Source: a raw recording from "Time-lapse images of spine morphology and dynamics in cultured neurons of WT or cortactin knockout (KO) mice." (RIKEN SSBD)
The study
Two confocal experiments compare wild-type and cortactin-knockout mouse neurons. Cortactin is an F-actin- and Arp2/3-binding protein concentrated in dendritic spines. One experiment follows spine shape over 80 min; the other follows GFP-actin turnover in single spines after photobleaching.

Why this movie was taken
It is one wild-type recording from the spine-shape experiment, collected for comparison with knockout recordings. It shows living dendrites and spines of hippocampal CA1 pyramidal neurons in culture (slice culture is inferred; age unknown). Grey is green fluorescence, inferred to be a cell fill showing shape; the construct is not recorded. No stimulus or drug is recorded. Single panel, five frames at 0, 20, 40, 60 and 80 min; 0.0515 µm per pixel, field 49 by 51 µm. Each frame is the maximum projection of a separate z-stack (18 to 21 planes, 0.5 µm apart). Depth covered differs between frames, so processes near the top or bottom may fade or appear for that reason alone. Depth is flattened and the brightest dendrite saturates. Planes were smoothed, and frames aligned and cropped; contrast is fixed (gamma 0.65), without bleaching correction.

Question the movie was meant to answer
Do spines on a wild-type dendrite change in shape, size, number or position over 80 min, and if so which ones and when?

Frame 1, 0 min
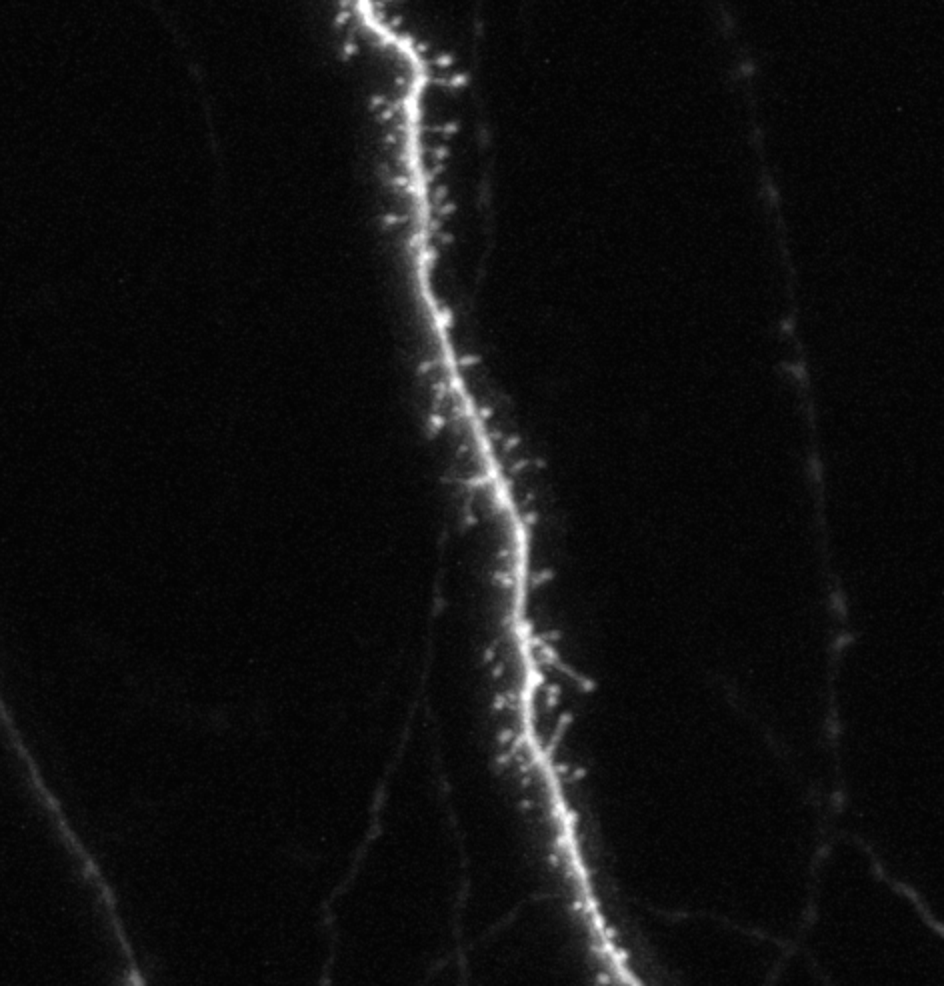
A CA1 pyramidal neuron receives most of its excitatory input on dendritic spines, and this dendrite carries them densely along most of its length. In a typical spine, a narrow neck partly isolates a head that holds the postsynaptic density and its glutamate receptors. Spines contain few microtubules, so their shape depends mainly on actin: Arp2/3 nucleates branched filaments that push the membrane out, while cofilin and other factors disassemble them. Cortactin binds both Arp2/3 and F-actin and is thought to stabilise branches. This wild-type neuron has it, so the recording gives the baseline of spontaneous remodelling against which knockout spines can be judged.

At the start the spine population is mixed. Many spines have a rounded head on a visible neck, others sit as stubby bumps on the shaft, and a few are long. In the lower half, one protrusion reaches about 3 µm and ends in a small head; farther up, on the opposite side, a thin process tapers without a clear head, like a filopodium. Such thin forms are usually the most changeable, so they are the ones to watch. Spines above or below the shaft are hidden in its glare. The fainter, beaded processes nearby are probably axons or dimmer dendrites. One frame cannot show which spines are stable.

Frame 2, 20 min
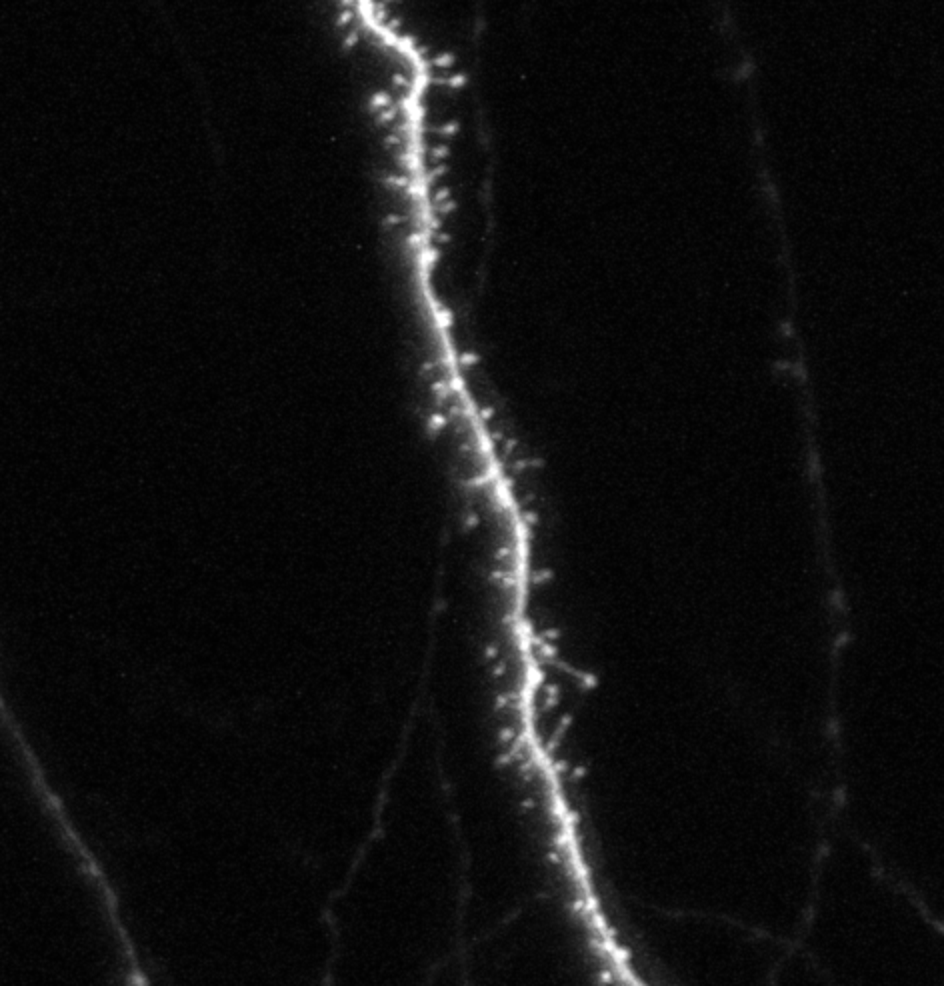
The dendrite keeps nearly all its visible spines over these 20 minutes while a few individual spines remodel, so the larger changes look local rather than shared along the branch. The headless, filopodium-like process loses roughly 1 µm of its thin outer part, leaving a shorter stub. Its actin was probably disassembling or flowing back faster than new filaments were added at the tip, although tilting in depth could also shorten it. Close to the top, on the same side, another spine brings its head nearly 0.5 µm closer to the shaft, by shortening or by leaning.

Other spines probably gain volume at the head. One on the upper dendrite, on the same side as that process, has a clearly larger, more than twice as bright head, and the long protrusion in the lower half has a head about one and a half times as bright. Branched actin growth could drive such swelling, but synaptic activity was not measured, and most heads brighten slightly in this frame, including two beside the long protrusion, so depth may contribute. On the opposite side from the filopodium, slightly higher up, one spine's head becomes dimmer and less distinct; shrinkage or a depth shift would both fit. Fading alone is not evidence of spine loss.

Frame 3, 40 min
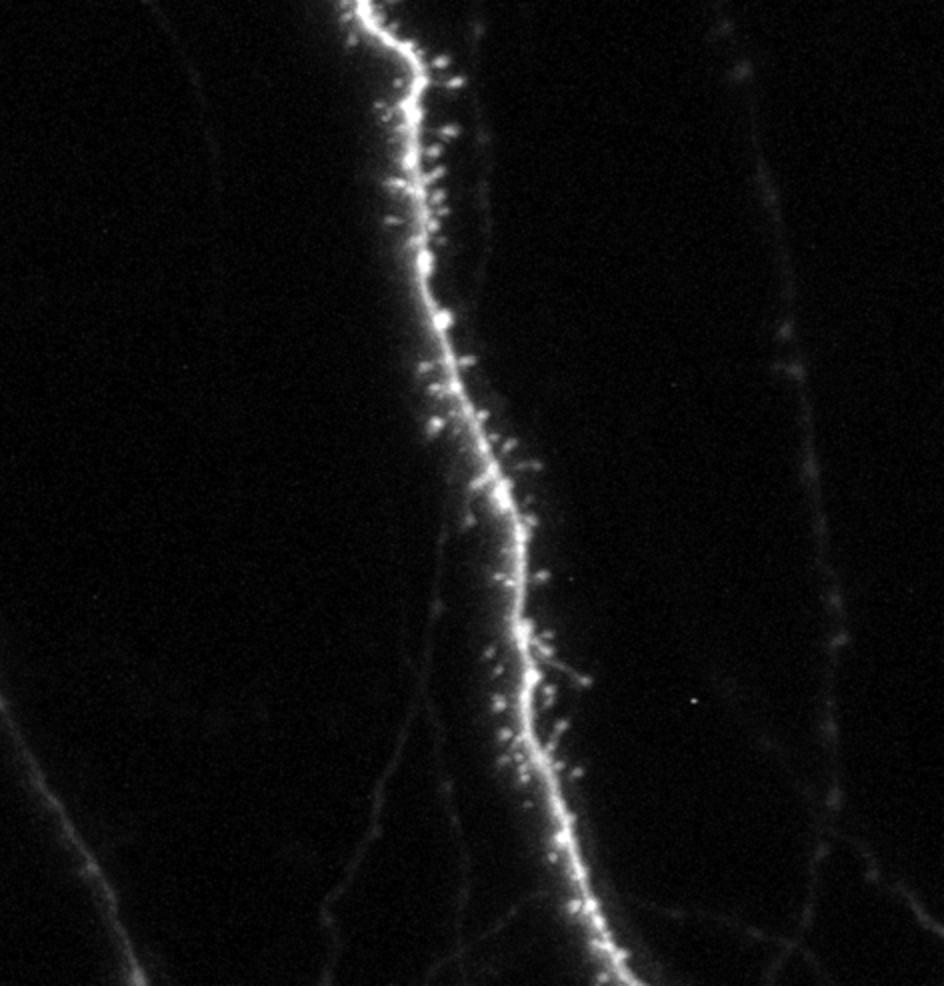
The dendrite still keeps most of its visible spines, but remodelling now splits into changes that reverse and changes that carry on. The long protrusion keeps most of its length while its head shrinks and dims, so the fuller head at 20 min did not last. Several spines beside it dim too, so a change of depth may explain part of this and it is weak evidence for actin fluctuating around a set size. The filopodium-like process does not regrow: it draws in by about another 0.3 µm and ends more bluntly, at a slightly different angle. Its actin may be reorganising from a thin bundle into a branched network, but a head is not yet clear.

On the upper dendrite, opposite the stub's side, a thin oblique spine continues to thicken and brighten, having been only a faint filament at the start, while the shaft beside it stays about as bright. This suggests real growth, probably by branched actin assembly, more than a passing fluctuation. Lower down, the second-longest spine draws its head about 0.3 µm toward the shaft. A small spine a few micrometres above the stub gains a more distinct head, as does one across the shaft, which makes loss less likely for the faded spines there. Near the top, a conspicuous large head on the stub's side fades strongly. Several neighbours fade with it, so different depth coverage is as plausible as shrinkage.

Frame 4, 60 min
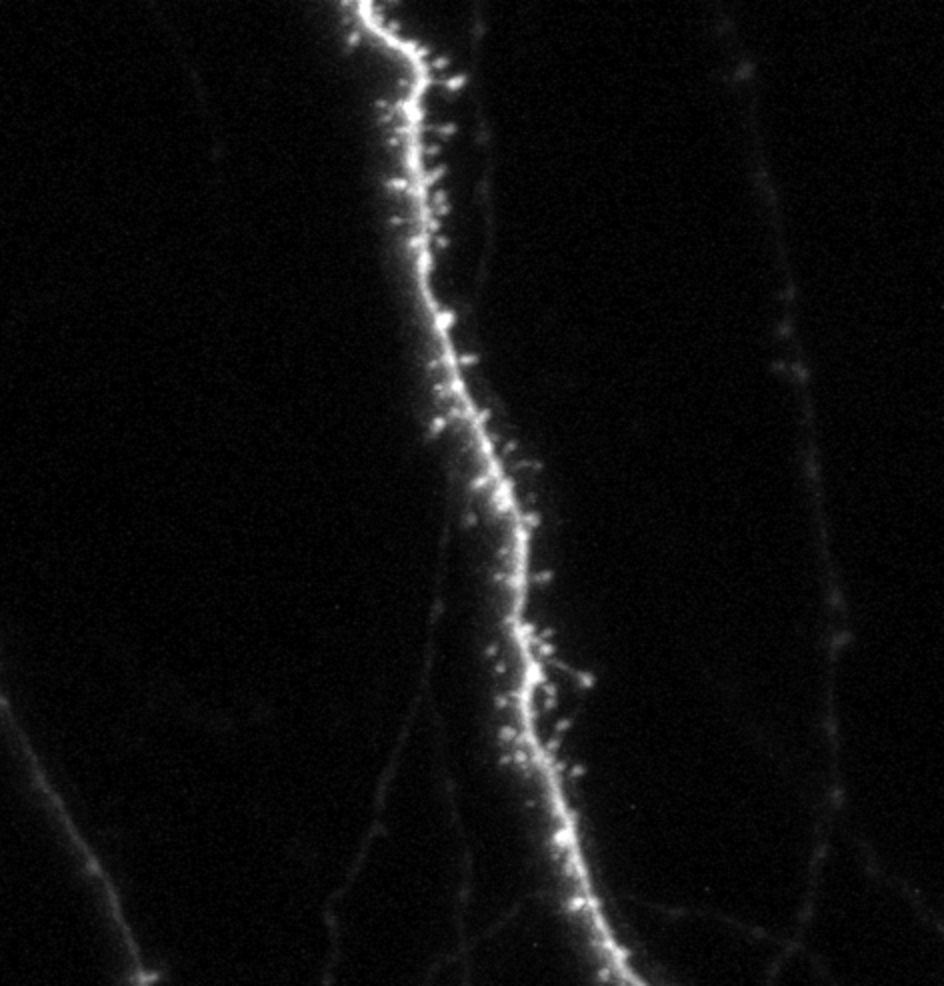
The dendrite again keeps most of its visible spines, and individual heads change in opposite directions, which argues for spine-by-spine control of actin. The long protrusion's head swells again, making it full at 20 min, small at 40 and full at 60, while its position barely moves. Spines beside it change much less this time, so its swelling is probably its own. Actin and membrane at the tip may be turning over around a maintained contact, though no synapse is labelled. Across the shaft and slightly lower, one head shrinks while its neighbour about 1.5 µm below enlarges. A depth shift is less likely to explain such opposite changes in close neighbours, but it cannot be excluded.

The former filopodium-like process shortens little further, if at all, and has a brighter, rounder end. This modestly supports its conversion toward a stubby spine, probably by branched actin assembly. Across the shaft from it, two thin spines dim but remain traceable, so they are not lost. Near the top, one outer head brightens while the one just above it dims. The oblique spine on the upper dendrite keeps the thickness it had gained, so its growth has lasted.

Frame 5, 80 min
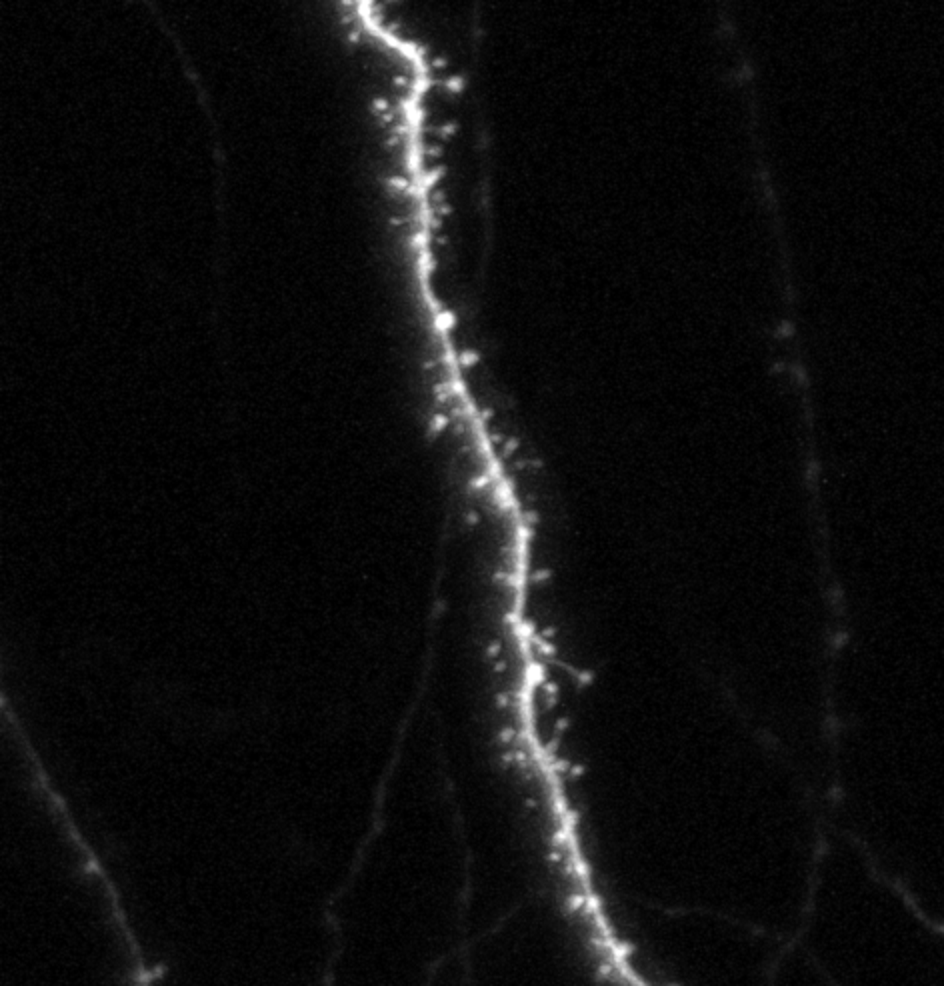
The dendrite ends the recording with nearly all its visible spines still traceable, so over 80 min this wild-type neuron mainly reshapes individual spines, with no clear gain or loss. In the mid-upper dendrite, an elongated spine with a slim head becomes round-headed: the head widens from about 0.4 to 0.6 µm across while the spine reaches about as far from the shaft as before. Branched actin assembly probably widened the head without drawing the spine in, although a tilt could contribute. The large stubby spine just above also bulges slightly farther from the shaft.

Higher up, the once filament-like oblique spine brightens strongly at its base and is now a stout protrusion, the clearest gradual growth in the recording. Some of that brightness may be overlap with the shaft. About 3 µm away across the shaft, a spine that began with a distinct head has become thin and faint, so growth and shrinkage run side by side on one short stretch. The former filopodium-like process stays short and bright-ended, so its retraction has persisted. Across the shaft, one thin spine gains a fuller head while its neighbour stays faint. The long protrusion's head becomes dimmer but not clearly smaller, its neck persists and its tip barely moves, consistent with fluctuation around a maintained contact.

Near the top, heads brighten on one side and dim on the other. A faint process nearby also becomes clearer, so differing depth coverage may explain much of this.

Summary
Spine actin is continually assembled and disassembled, so a spine can change shape while staying at the same site on the dendrite. Arp2/3-branched actin, thought to be stabilised by cortactin, widens heads, while disassembly and retrograde flow shrink them. Here the wild-type dendrite kept nearly all its visible spines over 80 min, and the clearest remodelling was confined to individual spines.

Between 0 and 20 min a filopodium-like process lost about 1 µm of its thin tip. It became blunter and slightly shorter by 40 min and ended as a short, bright-ended stub at 60 to 80 min. On the upper dendrite a faint, filament-like oblique spine thickened gradually into a stout protrusion by 80 min, while a headed spine about 3 µm away across the shaft became thin and faint. The long protrusion kept its tip almost in place while its head went from fuller (20 min) to small (40), full (60) and dimmer (80). An elongated mid-upper spine became rounder-headed between 60 and 80 min without shortening. Actin dynamics probably drive these changes, but the fill shows only shape, so actin, cortactin's contribution and synaptic activity were not observed. In one published study of cortactin-knockout neurons in culture, basal spine motility over 20 min matched wild type (PMC8303107), so such spontaneous changes need not depend on cortactin.

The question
Partly answered. Yes, some spines change shape and size: the filopodium-like process shortens (mostly 0 to 20 min, slightly more by 40) and stays short, the oblique upper spine thickens (0 to 80 min), the long protrusion's head fluctuates (0 to 80 min), and the elongated mid-upper spine's head rounds up (60 to 80 min). Position along the dendrite barely changes for spines that can be followed, though a few heads move 0.3 to 0.5 µm toward the shaft (one near the top by 20 min, the second-longest spine by 40). Visible number looks nearly constant, with no convincing gain or loss on the main dendrite. Spines above or below the bright shaft cannot be counted, and differing depth coverage makes brightness changes ambiguous, especially at 40 min, when neighbours tend to change together, and near the top at 40 and 80 min. Twenty-minute gaps miss faster changes, and one recording cannot establish a wild-type rate.

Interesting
1. The long protrusion's tip stays within about 0.4 µm while its head brightness varies, and neighbouring spines and the shaft share more than half of that shift. A presynaptic partner may anchor it. Moderately sure of the stability, unsure of the cause. Label presynaptic boutons and PSD-95, and image every minute.

2. Near the top, two neighbouring outer heads start similarly bright, but by 60 to 80 min one is larger and the other smaller. Nearby spines might compete for resources, or simply fluctuate independently. Low confidence, because they may differ in depth. Deeper stacks with volume measurements would test the change, and glutamate uncaging at one spine would test competition.

3. On the separate process beside the main dendrite, a side protrusion becomes evident near the field edge at 60 min and is clearer at 80. It could be a new spine or filopodium, or a varicosity remodelling. Low confidence, because the process drifts slightly and the structure may have been cropped earlier. Check the uncropped stacks, then use wider-field imaging with synaptic markers.

